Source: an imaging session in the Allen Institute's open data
# A neuron that kept firing while its rewards faded

For nineteen minutes, one neuron in a mouse's motor cortex controlled the animal's water supply. The mouse succeeded on ten of its first eleven trials, and on only 30% of its last 37. It looks like an animal giving up, yet the neuron was firing at least as often at the end as at the start. Its image had dimmed and the apparatus had been made less sensitive, so the same activity bought less water.

The surrounding circuit followed the water port, the tongue and the water, and did little to announce the neuron on which they depended. Its cells fired sparsely and largely independently, came together as the port arrived and grew quieter as the mouse drank. At rest they seemed to form two camps that took turns being active, but most of that alternation came from the tissue shifting under the microscope.

## The circuit and the task

The cells are excitatory neurons 155 µm deep in primary motor cortex, in the upper part of layer 2/3, in a head-fixed, four-month-old female mouse. This layer combines input from sensory cortex and thalamus and drives the deeper cells that send motor commands. The neurons carried jGCaMP8s, a fast, sensitive protein that brightens with the calcium admitted by spikes (Zhang et al., Nature, 2023). Two-photon imaging followed 157 of them at 58 frames per second. It also recorded the neuropil, the mesh of axons and dendrites between cell bodies, whose glow gives a rough average of local activity.

One cell, the conditioned neuron, was coupled to a motorised water port. After a tone, the port stepped towards the mouse whenever that cell's brightness exceeded a threshold, and stepped faster the brighter it was. Thirteen steps within ten seconds brought the port to the position where a lick released water. The mouse was rewarded on 62 of 108 trials. The same cells were followed at rest for 1.4 minutes before the task and 3.4 minutes after it. Blocks of optical stimulation, earlier and later in the session, are not considered here.

Other work with this task shows that mice typically raise the conditioned neuron's activity within tens of trials, while most of its neighbours change little (Daie et al., bioRxiv, 2026). All measurements below come from this one session, and the mouse's earlier training is unknown.

## 1. The neuron held steady while the link to reward weakened

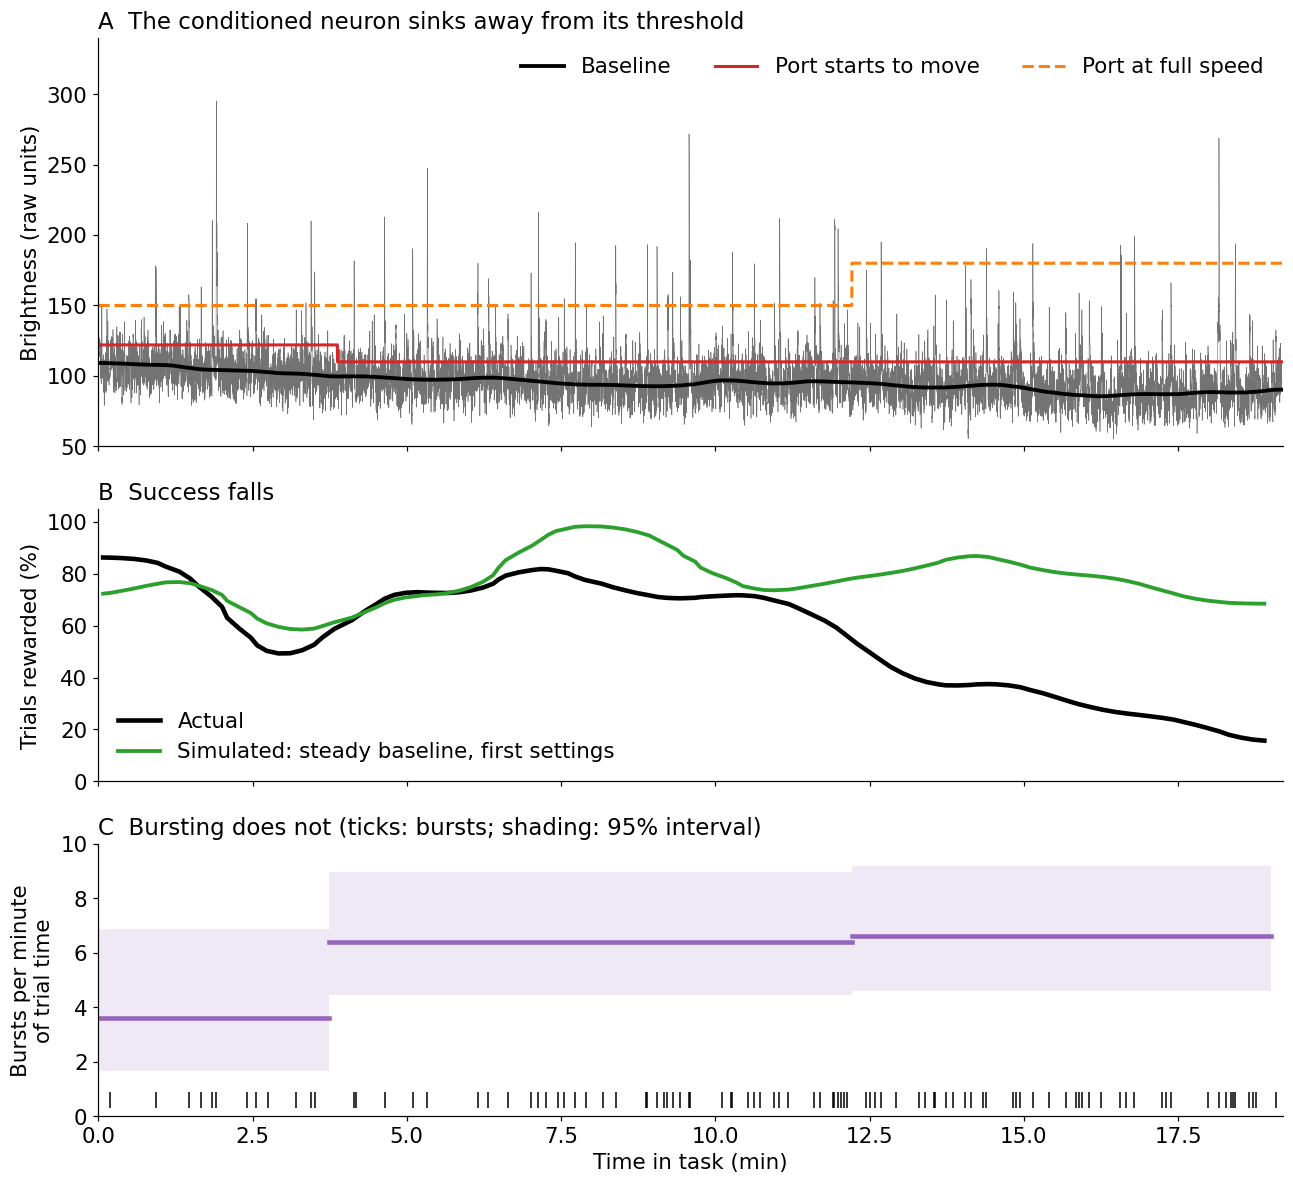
The conditioned neuron produced 97 distinct calcium transients, called bursts here although their spike counts are unknown. The average burst rose roughly 80% above baseline and fell by half in 0.2 seconds. It was a brief push, arriving about five times a minute.

Beneath the bursts, the baseline sank by 18%. The whole field dimmed by 24% between the first and last minutes, and 154 of the 157 cells dimmed with it. About half of the field's loss came in abrupt drops that affected even the darkest parts of the image, as if the detector's zero level had slipped, and the remainder was a gradual fade. Five minutes after the task the field was brighter than before it. This points to the instrument rather than to permanent bleaching, although the cause was not recorded.

Two adjustments divide the session into three periods. The threshold was lowered during trial 23, and from trial 72 the port's sensitivity was cut by 43%. Success across the three periods was 64%, 76% and 30%. Over the same periods the neuron produced 3.6, 6.4 and 6.6 bursts per minute of trial time, with no loss of relative size. The mouse also stayed ready to drink: in the last period it licked a median of 0.09 seconds after the port arrived, compared with 0.08 seconds in the middle period.

A simulation of the port, driven by the recorded signal, reproduces the outcome of 91% of trials. With a steady baseline and the original settings, the same activity earns 29 rewards in the last 37 trials, where the mouse got 11. Undoing only the cut in sensitivity gives 18. Dimming and reduced sensitivity are together enough to explain the collapse.

## 2. Bursts were a poor guide to reward, and learning was doubtful

A cell that is to be reinforced needs its activity to make a dependable difference. Here, 48% of port steps occurred outside any detected burst, because the threshold lay within reach of the baseline's flicker. That flicker was mostly measurement noise, with slower contributions that probably came from neuropil and small spike events. About half of the first ten rewards, and 14 of all 62, arrived without a detected burst. The excellent start therefore says little about skill.

The meaning of a burst then changed. Through trial 71, trials with a burst were rewarded 90% of the time and trials without one 47% of the time. Afterwards the figures were 41% and zero. At first a burst was nearly sufficient but unnecessary, and later it was necessary but often insufficient.

Did the neuron learn? Its rate nearly doubled after the first period, which resembles the published result. However, the early rate rests on nine bursts, and the upward trend is marginal at best (p from 0.04 to 0.3, depending on how the cell's brightness is measured). Of about 70 cells active enough to compare, at least ten showed a stronger rise. It showed no clear preference for the tone, bursting 6.3 times per minute in a trial's first two seconds and 5.8 times later on. It burst at least as often in the pause after a failed trial, when bursts could earn nothing.

Nor did the task lift it above its resting rate. By the stricter criterion applied to all cells, it fired 7.9 times per minute before the task, 4.3 during it and 8.9 afterwards. Perhaps half of this drop is optical: the cell stood out only half as brightly during the task, and the resting recordings, dimmed to match, yield six or seven bursts per minute. Modest reinforcement is possible, but so is a chance fluctuation.

## 3. At rest, two apparent camps of cells were mostly moving tissue

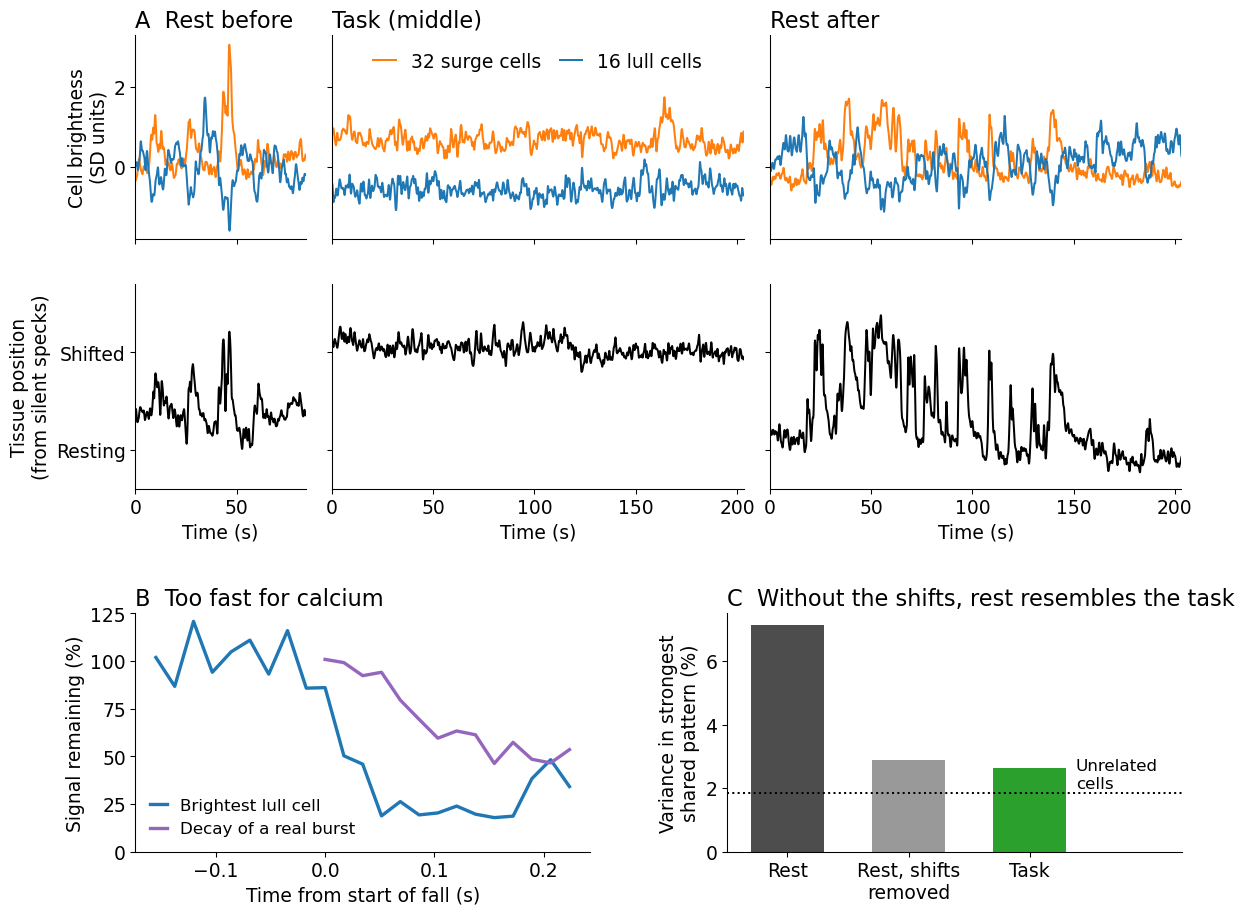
In the first rest period, 32 cells tended to brighten together. Call them surge cells. Another 16, the lull cells, dimmed at the same moments. The camps were still there half an hour later, in a rest period that played no part in defining them. Their averages were strongly opposed, with a correlation of −0.67, and each cell's allegiance was well preserved (correlation 0.81). Surges lasted from about one second to more than ten.

This looks like a pair of rival assemblies. But the microscope sees only a thin slice, and a small shift of the brain carries some cells into it and others out. The brightest lull cell repeatedly lost 80% of its light within about 0.05 seconds, far faster than a burst's calcium signal fades. Some 190 specks of tissue, which were not classed as cells and gave almost no calcium events in the task, showed the same alternation. Their brightness provides the gauge of tissue position in the figure, and it followed the difference between the camps with a correlation of about 0.8 in both rest periods.

Without the part of each cell's signal that follows this gauge, the opposition between the camps shrinks to −0.24. The average correlation between two surge cells falls from 0.12 to 0.02. A cell's camp probably says more about where it sits relative to the focus than about its wiring.

The likeliest cause of the shifts is fidgeting, although no record of body movement was available. Spontaneous movement is known to drive activity across awake mouse cortex, and some real firing probably came with the shifts: calcium events across all cells rose from 1.3 to 2.0 per minute. Lull cells produced about half as many events as usual, but a cell leaving the focus also loses detectable events. The conditioned neuron dimmed with the lull cells. It too burst less often during surges, a difference within chance for so short a recording (p = 0.13).

## 4. During the task the tissue held still and cells fired nearly alone

The alternation stopped during the task (correlation −0.10), when the tissue stayed in the shifted position throughout. Surge cells remained bright and lull cells dim, and across all cells the change in brightness from rest to task resembled the change during a surge (correlation 0.76). Either the mouse's posture or the microscope's focus could have held it there.

The strongest pattern shared across the population carried 7.2% of the variance at rest, but only 2.3–3.0% in equally long stretches of the task. Unrelated cells would give 1.9%. With the shifts removed, along with any firing that accompanied them, rest gives 2.9%. There is thus no good evidence that the task reorganised the circuit.

Activity during the task was sparse. The median cell produced 0.9 detectable events per minute, and the busiest tenth of the cells produced 40% of all events. Isolated spikes were probably often missed, so these counts are lower bounds. Among active cells, the intervals between events were at least as irregular as random timing would produce.

The conditioned neuron was among the twenty busiest cells, and it had almost no visible company. Its highest correlation with any other cell was 0.12, much like that of a typical cell in this noisy recording. Only about four cells rose detectably around the onset of its bursts, and in the preceding half second neither the population nor the neuropil built up. There was no sign that the mouse drove it by exciting the whole area. The trigger for each burst may have come from a few cells, from cells outside the imaged plane or from firing too weak to see.

## 5. The circuit answered as the port moved and the tongue reached out

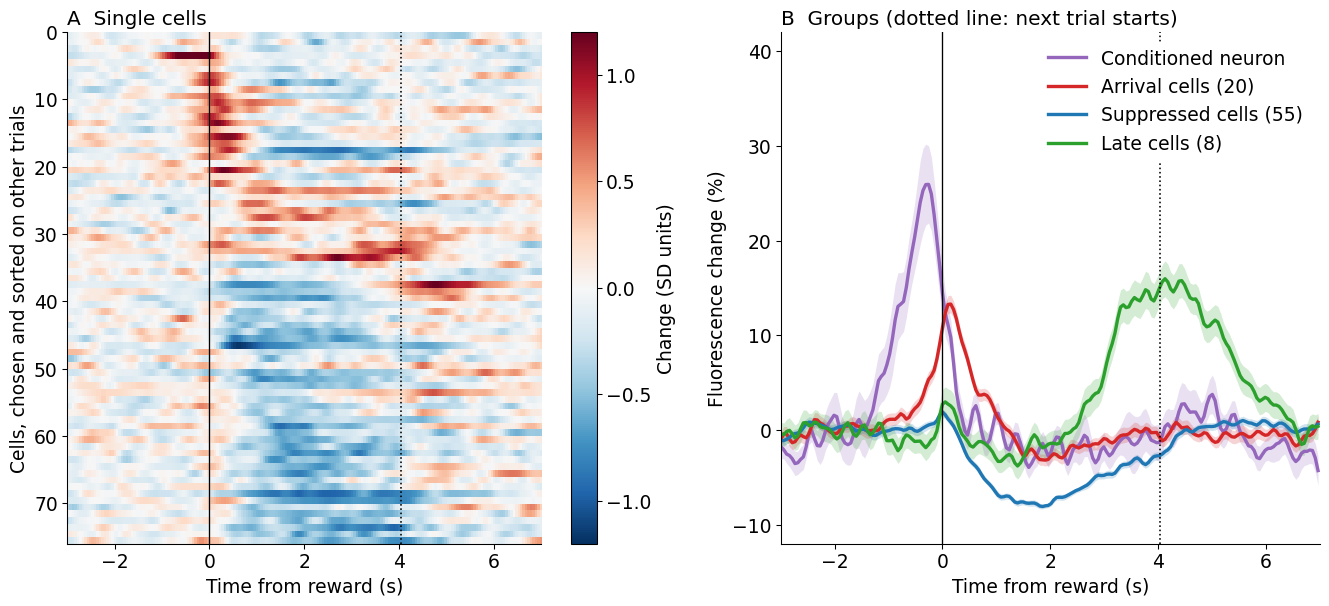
Although the neighbours did not anticipate the bursts, they did follow them. The neuropil brightened by 2.7% between a quarter and three quarters of a second after a burst, when the port was moving.

The flickering baseline supplied a natural test of why, since it sometimes moved the port without any burst. After 151 such steps, with no lick contacts nearby, the neuropil rose by 1.3% within half a second, and a handful of cells responded individually. At equivalent moments in other trials it rose by 0.1%, and flickers that did not move the port were followed by no rise. The port's movement thus seems to register in motor cortex, either as sound or touch or through a small movement the mouse makes in reply. In the published version of the task, a pole on the port signals its approach to the whiskers.

Around reward, cells became active in a consistent order. The conditioned neuron peaked 0.26 seconds before the rewarded lick, as the task's design nearly guarantees. Twenty arrival cells, 13% of the population, peaked as a group 0.15 seconds after that lick, with individual peaks spread from 0.2 seconds before to 0.5 seconds after. Widespread dimming and a late wave followed. The left panel shows this order on trials that were not used to sort the cells.

The arrival cells did not need a burst from the conditioned neuron. They brightened by 7.5% on rewards won without one and by 9.1% on the others, a difference within chance. They also began rising before the tongue touched the port, which suggests a role in sensing the approaching port or aiming the lick. Their reliability belonged to the group: the median arrival cell produced a distinct event on only about one reward in ten.

## 6. Drinking quieted the circuit more than licking did

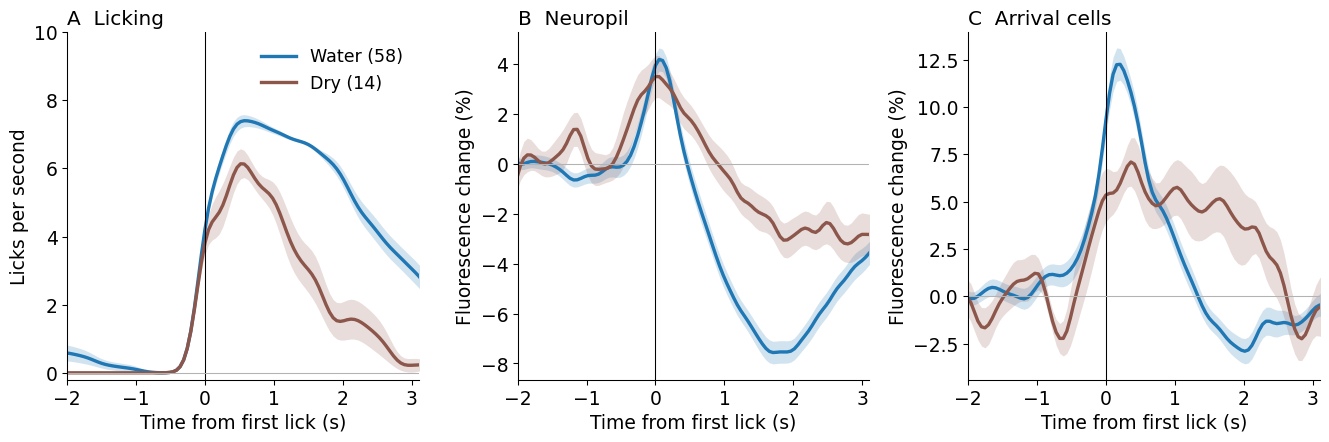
The most dependable response in the session was a fall in activity. The neuropil dimmed after 61 of the 62 rewards, reaching 7.7% below its earlier level at 1.9 seconds, while the mouse was still licking rapidly. The dip was equally deep for the first twenty rewards and the last twenty, and no tissue shift like those at rest accompanied it.

Cell bodies shared in it. Their calcium events fell from 1.8 per minute during trials to 1.0 during drinking. The conditioned neuron, which had usually just fired, burst only three times in 2.8 minutes of drinking. Fifty-five cells were significantly suppressed and eight excited. That imbalance partly reflects neuropil light mixed into the cells' signals: stricter corrections give 27 against 16, or even 14 against 14. The fall in distinct events is firmer evidence, remaining at a quarter to a third under the first of those corrections.

The mouse's mistakes help separate licking from drinking. On 14 occasions it licked a port that was still one to three steps short of its goal, and received nothing. These dry bouts began with a similar rise in the neuropil, but the subsequent dip averaged only 2–3%, compared with 6.4% over the same interval in 58 rewarded bouts. Dry bouts were about half as long, and too few were long enough for a firm comparison at equal length. However, the difference was already present just under a second in, when most were still under way (1.0% against 3.4%, p = 0.009).

The arrival cells made the distinction too. Their first peak was smaller in dry bouts, but between about one and two and a half seconds they remained 4.4% above baseline, whereas with water they had already fallen just below it (p = 0.002). They seem to stay active while water is still being sought and to stop once it comes.

One plausible mechanism is a handover. Rhythmic licking is known to be generated in the brainstem, so this patch of cortex may be needed for reaching the port and then released when drinking begins. Alternatively, water may simply still the rest of the body. Changes in blood volume could also deepen the optical dip. Whether local inhibition rises or excitation is withdrawn cannot be told from excitatory cells alone.

## 7. A late wave followed drinking, and the last outcome lingered briefly

As drinking ended, eight late cells became active. Together they peaked 16% above baseline about 4.1 seconds after reward, just as the next trial began. The circuit therefore entered a trial in a different condition after success than after failure.

In the first second of a new trial, population activity distinguished the previous outcome with a score of 0.84 on held-out trials, where 0.5 is chance and 1 is perfect. The other cells did nearly as well without the late cells. The score fell to about 0.7 over the next two seconds and was indistinguishable from chance by the fourth. Activity around the start of a trial did not predict whether that trial would succeed.

Daie and colleagues found that learning-related changes in connectivity were concentrated in neurons active before trial onset, which makes the late cells interesting. Here, however, they need not be remembering a reward or preparing anything. After a success the mouse had only just been drinking, and the port had further to retreat. After dry bouts the group rose about half as much at most, and not reliably, although a few of its cells responded alike with or without water. A rebound from suppression, or a change of posture after drinking, would explain them equally well.

## What this session suggests

In this patch of layer 2/3, cells fired sparsely and largely independently. What organised them during the task was the sequence of events around water: a small response to each movement of the port, a brief gathering at its arrival, a quieting during drinking and a late wave as drinking ended. The larger swings seen at rest were mostly movement of the tissue.

The conditioned neuron kept firing while its hold on the port weakened, and throughout it shared that control with noise. It remains a guess that this unreliable link limited learning, but the guess can be tested across sessions: if it is right, conditioned neurons should gain most when their bursts account for most of the port's movement.

